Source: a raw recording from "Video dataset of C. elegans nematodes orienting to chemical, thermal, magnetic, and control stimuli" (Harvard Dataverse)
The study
The authors filmed groups of C. elegans in chemical, thermal, magnetic and control conditions and tracked animal centroids, to compare the behavioural strategies of worms migrating in each.

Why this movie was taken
It is one of several repeat thermal assays, in the raw version without track overlays. Nominally 20-30 wild-type (N2) day-1 adults, raised at 25 C, were placed together in a droplet at the centre of a 10 cm agar square, at about 23 C in a 0.5 C/cm gradient (20 to 25 C edge to edge) present throughout. The gradient's direction in the image is unknown. Worms can crawl away only once the droplet is absorbed, at an unrecorded time. Single greyscale USB-microscope view, no fluorescent marker; worms are small bright curves that merge when clumped and may leave or re-enter. Only the central ~36 mm is seen (roughly 56 µm/pixel, inferred). 360 frames, 5 s apart, about 30 min (inferred; no timestamps). Undulations are not resolved. Background subtraction and dimming of static features also dim worms that stay put and leave dark halos around clumps.

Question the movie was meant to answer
How do worms released at the centre of a thermal gradient move over time, and do they show any preferred direction?

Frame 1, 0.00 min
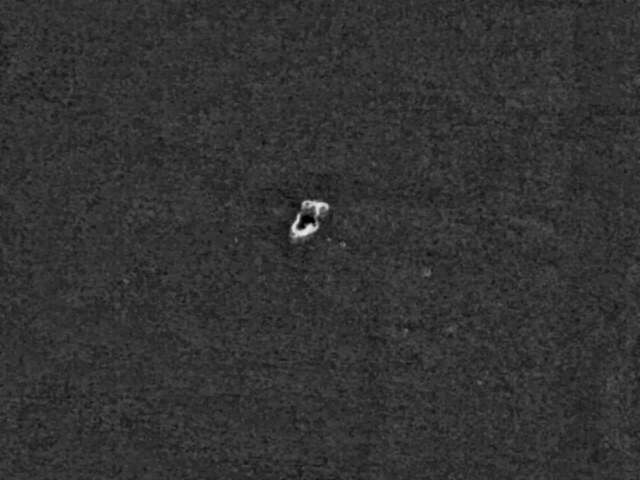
The system is a group of young adult C. elegans, each about 1 mm long, that crawl by passing dorsoventral bends along body-wall muscle and reorient with reversals and turns. From other work, the AFD neurons in the head sense warming through receptor guanylyl cyclases and cGMP-gated TAX-2/TAX-4 channels (PMC9725164). Through AIY and other interneurons, they adjust turning and steering relative to a remembered cultivation temperature. These worms were raised at 25 C and start near 23 C, so that memory would favour the warm side. However, at 0.5 C/cm a crawling worm would meet changes of only about 0.01 C per second or less, so random search could mask a bias. The experiment asks whether dispersal has a preferred direction.

At present the population has not dispersed: the worms are packed into one clump about 2.7 mm long and 1.5 mm wide, and no clear crawler is visible on the surrounding agar. Curved, body-like strands surround a dark centre, which suggests worms massed along the rim of the remaining droplet, probably held by surface tension, although background subtraction may exaggerate the hollow. Individuals cannot be counted. Swimming in liquid gives little net travel, so this clustering probably reflects confinement and says nothing yet about temperature preference.

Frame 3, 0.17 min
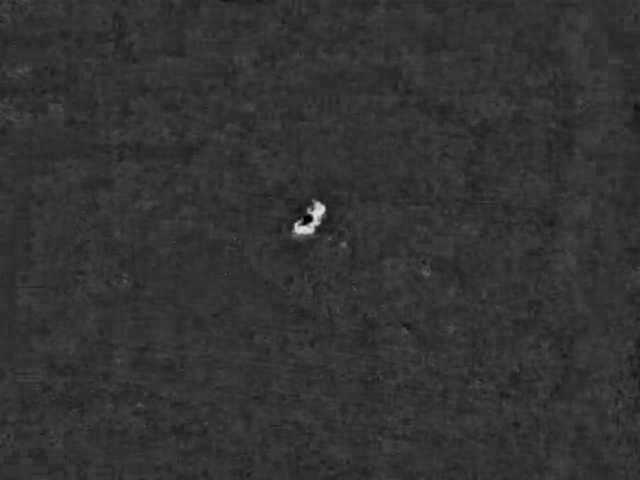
The worms are alive and moving vigorously against one another, but the group has not begun to disperse. Over 10 s the looped strands at one end of the clump fold into a compact lobe, and the side of the ring opposite the thickened strand opens. Both steps are visible from one 5 s frame to the next, so bodies are shifting by a good fraction of a worm length. Drifting or paralysed animals would be unlikely to rearrange this way, although a shrinking water film could help draw bodies together.

The clump stays in place, and no worm separates onto the agar. Body-wall muscle is therefore probably producing bends that mostly push neighbours or liquid; swimming and crawling cannot be told apart at this sampling. The dark centre persists while the worms around it rearrange, which fits either a droplet remnant or a subtraction imprint. The now-open outline weakens the earlier idea of worms lining a complete droplet rim. Thermal preference remains untested.

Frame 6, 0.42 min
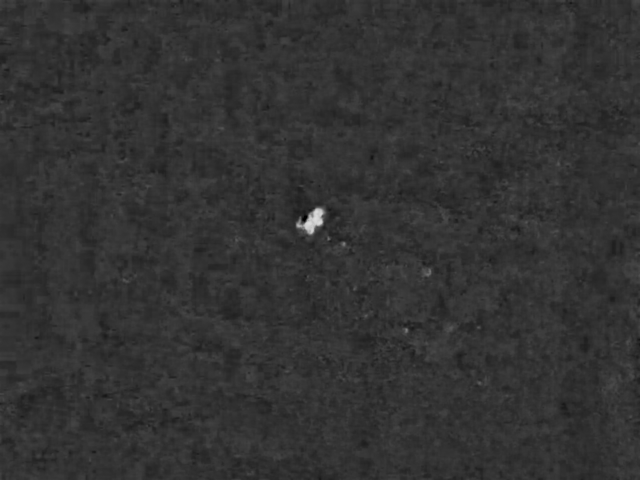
The worms are drawing together rather than dispersing. Over 15 s the open crescent closes into a denser, lobed mass, with its long axis about a quarter shorter. The strands at one end gather into a smooth lobe first, then bodies spread across much of the dark hollow, and by the last frame the rounded lobes have formed. On the far side of the hollow, a thinner, hooked strand, probably one or a few worms, still joins the mass.

Active bending probably reshuffles the bodies, while a thinning water film may pull them inward by capillary force; the two cannot be separated here. Social attraction is less likely, because N2 carries a high-activity form of the neuropeptide receptor NPR-1, which in other work suppresses aggregation on food. The dark patch shrinks as worms cover it, so it does not exclude them, though its nature remains unclear. No worm has detached, so there is still no directional choice to read.

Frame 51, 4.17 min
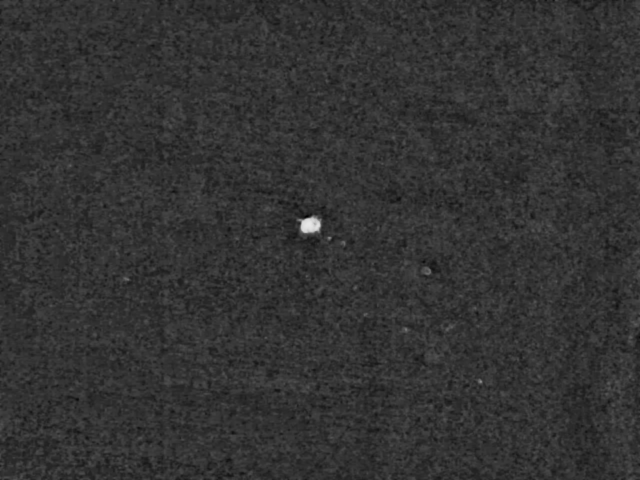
The worms have packed into a tighter ball and still have not dispersed. The mass goes from a lobed shape about 1.8 mm long to a compact one about 1.1 mm across on average, roughly one body length. Most of this tightening is done by about 1.2 min; after that the core holds its size while short thin projections, probably heads or tails, appear at the rim, curl and withdraw, so at least some worms are still bending. One reaches far enough near 2.7 min to stretch the outline briefly to almost 2 mm, then draws back.

At this size, 20-30 adults would have to overlap or stack. In other work, capillary forces draw nematodes together in thin liquid layers, so a shrinking water film is a likely cause here, probably with active reshuffling, although no liquid is visible to confirm it. Entanglement could help to hold them. A freely crawling adult typically covers a body length in several seconds, so nearly four minutes without a visible escape suggests restraint rather than indecision. The small spots nearby stay fixed and are not departing worms. Thermal preference remains untested.

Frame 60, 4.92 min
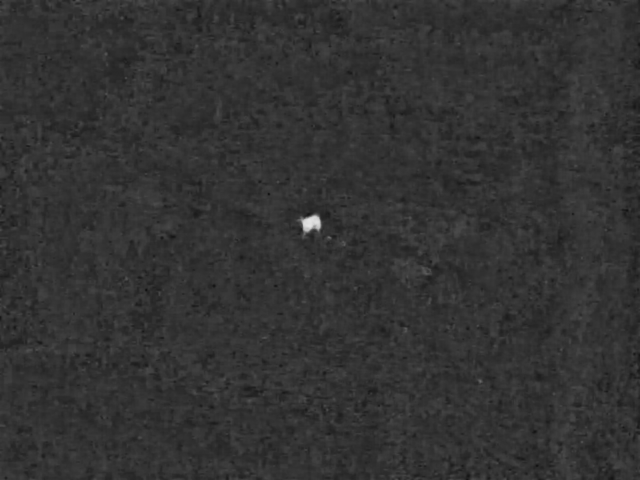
The worms are still held in one knot, but the knot has stopped tightening and they are now working it from inside. Over 45 s its span stays near one body length while its outline keeps changing: the rounded mass becomes notched and two-lobed, then broadens. By the end it is angular, with a fresh notch on the opposite side. A thin projection, probably a head or tail, reaches about 0.3 mm beyond one corner throughout, so at least one animal stays partly outside without pulling free.

A passive clump drawn in by a shrinking film should stay rounded, so these shifting lobes and notches point to body-wall muscle bending worms against one another. The film may now be thin enough for stiff bodies to deform its edge, but still able, perhaps with entanglement, to hold them. Capillary pull remains a possible explanation for the earlier compaction, less so for this reshaping. No worm has detached, and a projecting body part is not a choice of heading, so thermal preference remains untested.

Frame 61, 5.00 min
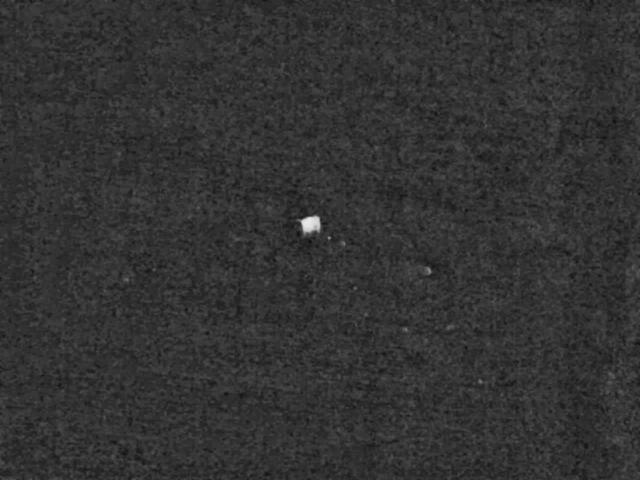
The worms remain locked in one knot and are still shifting against each other. Within this single 5 s step, bodies fill much of the notch in the knot's edge, leaving a squarer mass of about the same span, roughly one body length. The thin projection on the opposite side, probably a head or tail, stays out but gains no clear ground. A notch that closes this quickly without overall shrinkage fits bending worms sliding into the gap better than further capillary tightening, although one step cannot exclude a local pull by the remaining film.

No worm has left. The fleck further out on the agar looks sharper but has not moved, and several fainter ones appear as the grain of the whole image changes, so these are more likely a change in image rendering than dispersing worms. Restraint still outweighs propulsion, and thermal preference remains untested.

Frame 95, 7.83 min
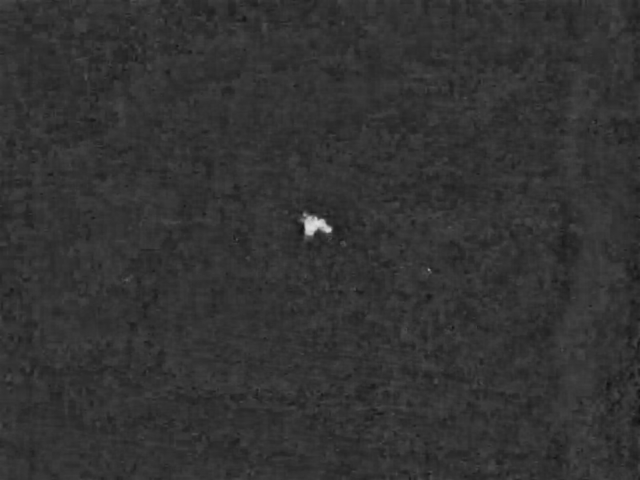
The knot is starting to loosen after minutes of confinement, although no worm has broken free. The worms keep reshaping the mass, then stretch it to about 1.6 mm by 6.4 min. By the end, a blunt arm about 0.7 mm long juts from one side, widening the knot to nearly 1.9 mm, while a small knob, probably a head or tail, pokes out near the opposite side. The arm takes its clear form only in the last half minute. It looks too broad for a single adult, so it is probably several worms bundled together or one tightly bent, though blur may thicken it.

This reverses the earlier compaction, as expected if agar absorption and evaporation are weakening capillary restraint and letting body bends push outward. Worms straining against an unchanged film could look similar. The surrounding specks fade without moving, supporting static debris. One attached arm is not a heading, so thermal preference remains untested.

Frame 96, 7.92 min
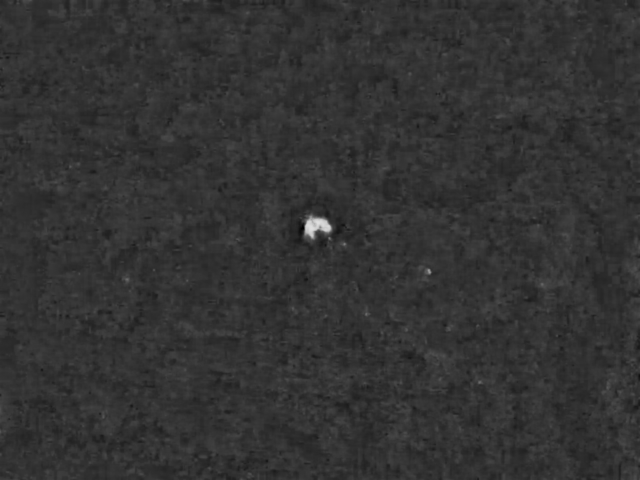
The worms are still bound together, and the arm that jutted out half a minute ago has not become an escape. In this 5 s step its tip gains no ground. Bodies fill the dip between arm and main mass, turning the two into a thick arch open on one side. At the arch's other end, the blunt lobe narrows to a point reaching about 0.2 mm further out, possibly a head or tail, while the small knob on the opposite side is no longer distinct. Its withdrawal brings the overall span down to about 1.6 mm, while the area the worms cover hardly changes.

Body-wall bending that slides neighbours past each other probably explains this better than renewed capillary tightening, since the knot does not lose area. Part of the sharper outline may come from an image refresh, because fixed specks across the agar brighten at the same moment without travelling. Loosening has not progressed to release. No worm has left, so thermal preference remains untested.

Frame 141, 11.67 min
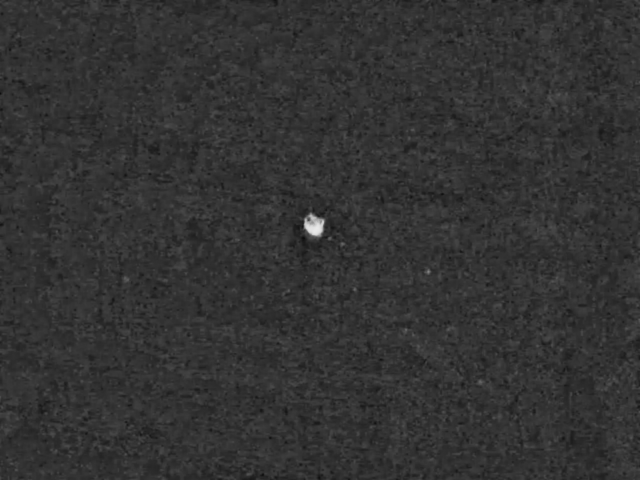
The first worm has broken free, so the restraint can now be overcome, at least by one animal. It stretches out of the knot from about 9.1 min and is clear by 9.25 min. It then crawls outward at about 0.2 mm/s, a vigorous pace, to about 10 mm by 10.0 min. There it reverses its course and comes back along roughly its outward route at 0.2-0.25 mm/s. It is 5-6 mm out at 10.4 min and joins the knot again by 10.75 min. Soon afterwards looped bodies project from the mass.

Its reorientation fits local search, in which reversals and turns interrupt runs after food is lost, although so direct a return could also follow a trail or another cue from the release site. Ten millimetres spans at most about 0.5 C here, so a thermal response is possible, but one out-and-back trip shows no preference. The others still bend against each other, yet end in a compact mass about 1.1 by 1.4 mm. Residual liquid or entanglement probably still holds them, and the returning worm may have been recaptured.

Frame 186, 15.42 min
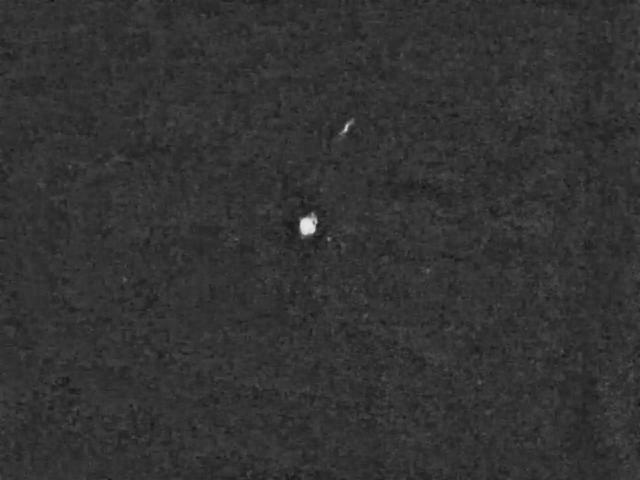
A second escape is now visible: one worm, possibly the earlier explorer, has left the knot while the others stay bound. A slender strand reaches out at 12.3 min but is back in the mass by 12.9 min, probably an attempt that failed. The knot then stretches to nearly 2 mm by 14.2 min, and at 14.8 min a slender body juts out on the same side as the earlier strand. A worm is clear on that side by 15.2 min, and at 15.4 min it lies about 6 mm out. Over its last 15 s it covers about 3.5 mm, or 0.23 mm/s, a vigorous crawl.

The remaining knot then spans only about 1.0 by 1.3 mm, so one departure has not released the group. Residual liquid or tangled neighbours probably still hold them. The repeated exit side may simply mark where the film or packing is weakest. Six millimetres covers at most about 0.3 C, so this single departure shows no thermal preference.

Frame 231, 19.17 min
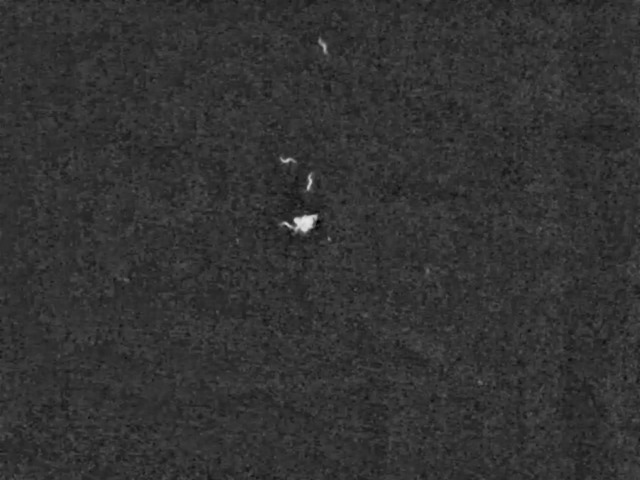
The restraint on the group is weakening: three worms leave within about a minute, where earlier only one was free at a time. Until about 17.9 min the knot keeps its span of about one body length, with only brief projections. One worm then detaches at 18.25 min and a second by 18.5 min on one flank. A single free body there rounds up about 3 mm out and straightens within 5 s, as an omega turn would produce. One of the pair then crawls around to another side, while the other is back against the knot by 19.0 min. A third worm leaves the adjacent side by 19.1 min, and another body extends from the first flank. Thinning liquid and fewer entangled neighbours probably make each escape easier, but leaving is still reversible.

The earlier escapee runs to 12-13 mm out at 0.2 mm/s or more, skirting the limit of the view. It coils at 18.1 min, comes back to about 8 mm, coils again at 18.8 min and heads out. The agar continues beyond the view, so no wall forced those turns; they fit local search better than a sustained thermal run. The three free worms all end on one side, but the exits used two, and so few worms with an unknown gradient direction cannot establish thermal preference.

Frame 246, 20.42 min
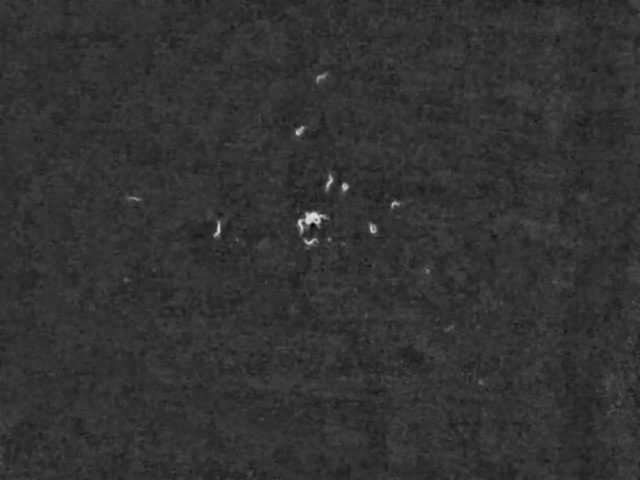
The group is now dispersing in earnest: restraint that held the knot for about 19 minutes gives way within roughly a minute. The worm projecting at 19.2 min is free by 19.3 min. Others then peel off two sides, including a 2 mm strand, probably two worms in file, and by 20.0 min eight are loose. Falling capillary hold and fewer tangled neighbours probably reinforce each other, because each departure loosens those left.

By 20.4 min nine bodies lie free, from about 1 to 10 mm out; the earlier escapee has left the view at about 19.4 min. The outermost on one flank covers about 3 mm in 15 s, a vigorous 0.2 mm/s crawl. Others look coiled, and one compact body straightens within 10 s, consistent with an omega turn. Runs mixed with such turns fit local search.

Exits now extend to three sides. The fourth side holds only a body beside the knot, most likely a worm that had left one flank, turned back after about 2.5 mm and returned. Even during the burst, then, departure is not final. This early unevenness may reflect how worms peeled off rather than thermal preference.

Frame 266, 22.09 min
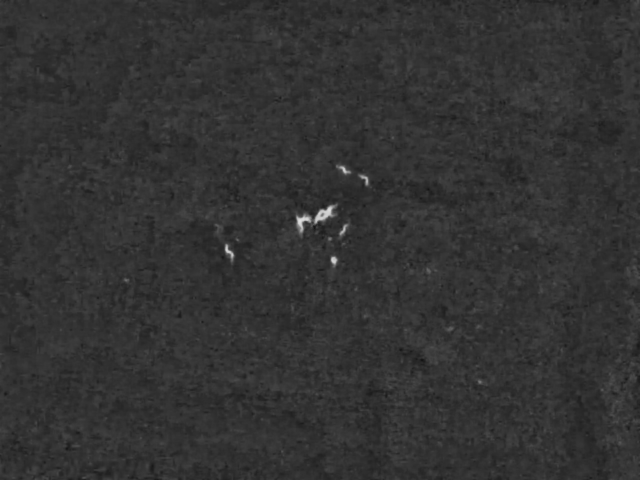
The burst of departures gives way to local search: two worms run out of view while the rest turn back or linger near the release point. By 21.0 min these runners are about 17 and 12 mm out, on roughly perpendicular headings at 0.15-0.2 mm/s, and they are gone by 21.3 min. Another worm contracts into a compact body about 6 mm out, uncoils, and heads back to about 4 mm by 21.8 min, as expected after an omega turn. A flank worm shuttles around 4-6 mm out.

Only about five separate bodies remain at the end, so some probably rejoined their neighbours, and dispersal is less sustained than the last note suggested. The knot nevertheless stretches, and by 22.1 min it is drawn into two small bundles with at most a thin bridge between them, consistent with weaker capillary hold and fewer entanglements. At its edge one curved, worm-length strand keeps its place and shape while neighbours come and go, so it may be a worm that is not moving, or residue.

A coiling body now lies about 2.5 mm out on the previously sparse side. Divergent exits and repeated returns show no shared thermal heading, though few worms and shallow cues could hide a weak bias.

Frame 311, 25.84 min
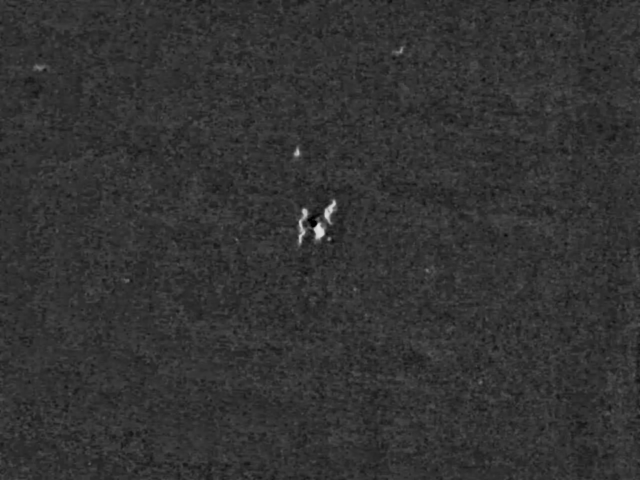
Escape no longer leads to steady dispersal: the worms can now separate from the knot, but most turn back. By 23.3 min several string out along one side to 5-6 mm. At 24.0 min three compact bodies, probably worms coiling in turns, lie about 4 mm out. Most of this outlying group then crawls back to the knot over the next half minute, leaving one close by and one farther out. On the opposite flank, a worm about 7 mm out comes back to 3-4 mm, coils, then crawls into the knot by about 25.1 min. Capillary pull cannot reach that far, so local search, perhaps aided by moisture or food residue, explains these returns better.

The remaining outer worm runs about 5 mm in 35 s (0.15 mm/s), then stalls about 11 mm out. Another crawls in from outside the view at 23.6 min, advances about 1.5 mm, then settles about 17 mm out and stays put, so it is a worm that returned, possibly one of the earlier runners. The three free bodies end in one broad half around the release site, but with two stalled and many worms still central, this is not evidence of thermal preference.

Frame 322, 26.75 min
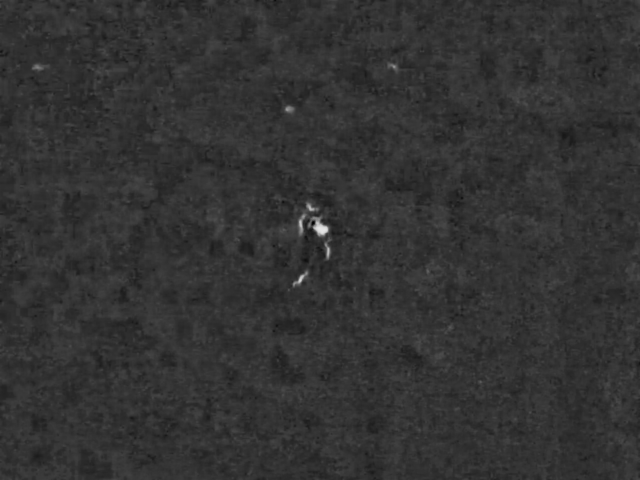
Worms continue to leave the release site, and a new exit on the opposite side from the three distant worms weakens the impression of a favoured half. The bundle beside the main mass first draws back against it. From 26.4 min slender bodies extend from the opposite edge, and by 26.75 min one worm is free about 3 mm out. Its last 10 s fit a 0.1-0.15 mm/s crawl. A second trails closer in, while another separates on the far side. Looser packing and little remaining liquid probably make these exits easy.

Farther out, one worm runs about 2.4 mm in 20 s, then dwells around 6-7 mm out. The worm that had stalled near 11 mm was only pausing: it moves about 1 mm, coils, then shifts by less than a body length on a changed heading, as an omega turn would produce, and ends about 10 mm out. The most distant body remains still. Short runs, pauses and reorientations fit local search, with no shared thermal heading evident.

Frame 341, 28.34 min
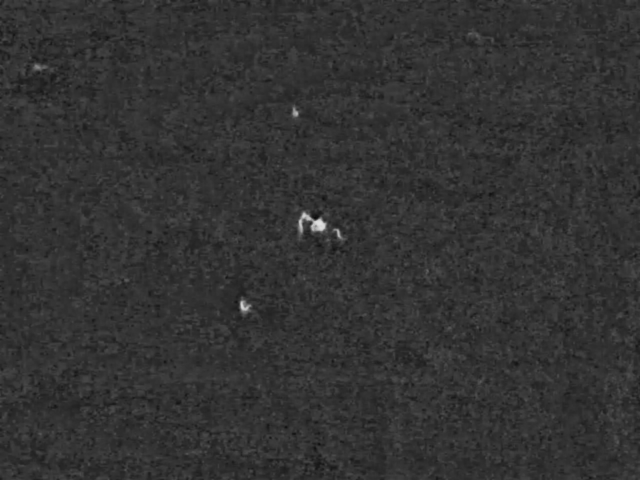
The free worms are spending more of their time dwelling than travelling, while the release site probably still holds most of the visible worms. The new escapee runs about 2.8 mm in 15 s (0.19 mm/s), then stays around 6 mm out for over a minute, bending between zigzag, hooked and compact shapes. Another near 6.5 mm also shifts by less than a body length. Reversals and turns that cancel forward progress, as in local search, would explain this better than immobility.

The worm near 10 mm lingers until 27.5 min, then runs outward at about 0.1 mm/s to roughly 14 mm, so dwelling can switch to a run. The most distant body remains still; it crawled to that spot minutes earlier, so it is most likely a resting worm rather than debris.

The second trailing worm and another strand are back with the knot by 27.0 and 27.8 min, so exits are less easy than I suggested. By 28.3 min another worm detaches on a new side. Headings remain divergent, with no evident thermal preference.

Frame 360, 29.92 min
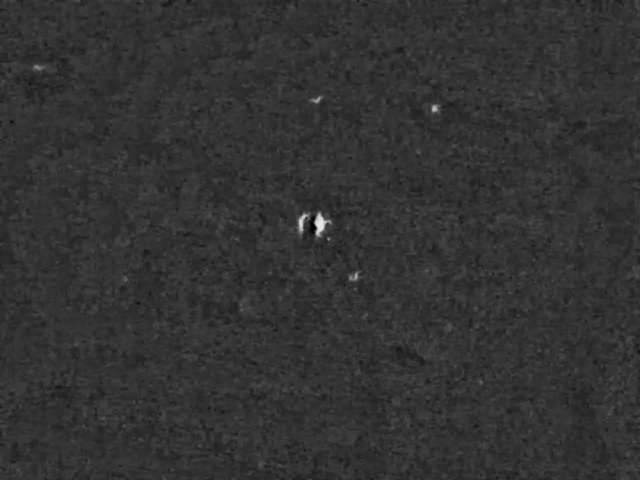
The worms are still searching around the release site, and outward runs keep being reversed. The newly detached worm is touching the knot again by 28.6 min, so it had not escaped. The dweller near 6 mm straightens and runs back at about 0.17 mm/s, and reaches the knot by 29.4 min. One worm, possibly the same one, then leaves and reaches nearly 4 mm.

The runner near 14 mm turns, covers about 5 mm at slightly under 0.1 mm/s to reach about 9.5 mm, then lingers there, alternately bending open and coiling. The worm near 6.5 mm dwells until 29.7 min, then resumes crawling. Runs, coils and returns fit local search; moisture or residue may favour rejoining.

Within the knot, the main mass keeps reshaping. The curved, worm-length strand beside it has kept its place for about nine minutes while others crawl past, so it is probably a resting, stuck or dead worm, or residue, rather than an active one. Near 30 min, few worms are free and many probably remain central. Three of the four free bodies in view lie in one half, but repeated returns show no shared heading, and so small a number can neither establish nor exclude a weak bias.

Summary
This system is a group of adult worms whose body-wall bending competes with physical restraint, then produces search once they are free. From other work, AFD thermosensory neurons and AIY bias such turning and steering by temperature.

Within about 1.2 min the worms drew from a looped clump about 2.7 mm long into a ball about 1.1 mm across, possibly through capillary pull from shrinking liquid. Until about 9 min they kept reshaping the knot, so they were active but held. The first worm was free at 9.25 min, reached about 10 mm and crawled back into the knot by 10.75 min; a second was free by 15.2 min. Three more left between 18.2 and 19.1 min, one returning, then restraint failed quickly, leaving nine bodies loose by 20.4 min, probably because drier agar and fewer entangled neighbours helped each other.

Afterwards, worms crawling at 0.1-0.2 mm/s mixed runs with pauses, coils and returns, as in local search. Two ran out of view near 21 min and one worm re-entered at 23.6 min, yet at 29.9 min many probably remained central.

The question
The movie answers how the worms move clearly, but direction only partly. Release was late and staggered, with a burst at 19-20.4 min, then short runs that often reversed. Individual headings diverged: exits took three sides by 20.4 min, runners at 21.0 min took roughly perpendicular headings, and a new exit at 26.75 min opposed the apparent bias. Positions were nevertheless uneven, with about three quarters of free-worm sightings after 18 min in one half around the release site. These sightings repeat a few lingering worms, that half was chosen after the fact, and one of two no-stimulus controls reached 69% by the same measure (the other 55%), so this is not established as a preference.

It cannot show whether thermotaxis is present or absent. The gradient direction is unknown, many worms stayed clumped, others left the view, and merged bodies hide identities. The slow release itself need not be thermal: in a no-stimulus control the worms also began in a compact clump, loosened over many minutes and were still partly central at 30 min.

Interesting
Release looks cooperative. Five exits occurred by 19.1 min, two of them reversed; by 20.0 min eight worms were loose. Each departure may loosen the remainder, or the film may simply have failed suddenly. Confidence in the burst is high, in cooperation low. Vary worm number and droplet volume while imaging liquid thickness.

Free worms repeatedly came back, one from 10 mm along roughly its outward route and another from 7 mm, beyond capillary reach. In other work local search off food lasts about 15 min (PMC4358340), so returns at 20-30 min are rather late for it unless confinement delayed the switch. Worms may instead follow moisture, residue or pheromone; indole ascarosides attract hermaphrodites (PMC3254649). Confidence that returns occur is high; that they are attracted is low. Compare return rates with simulated walks, and test washed worms, a blank droplet spot and ascaroside-deficient *daf-22* donors.

Some worms dwelt for over a minute, then ran: one near 10 mm resumed to about 14 mm. One worm-length strand at the knot never moved from about 20.5 min and may be a stuck or dead animal. Dwelling could reflect switching between behavioural states, recovery from confinement or thermal effects. Confidence in switching is moderate, in cause low. Track single worms at high frame rate, with and without gradient and droplet confinement.

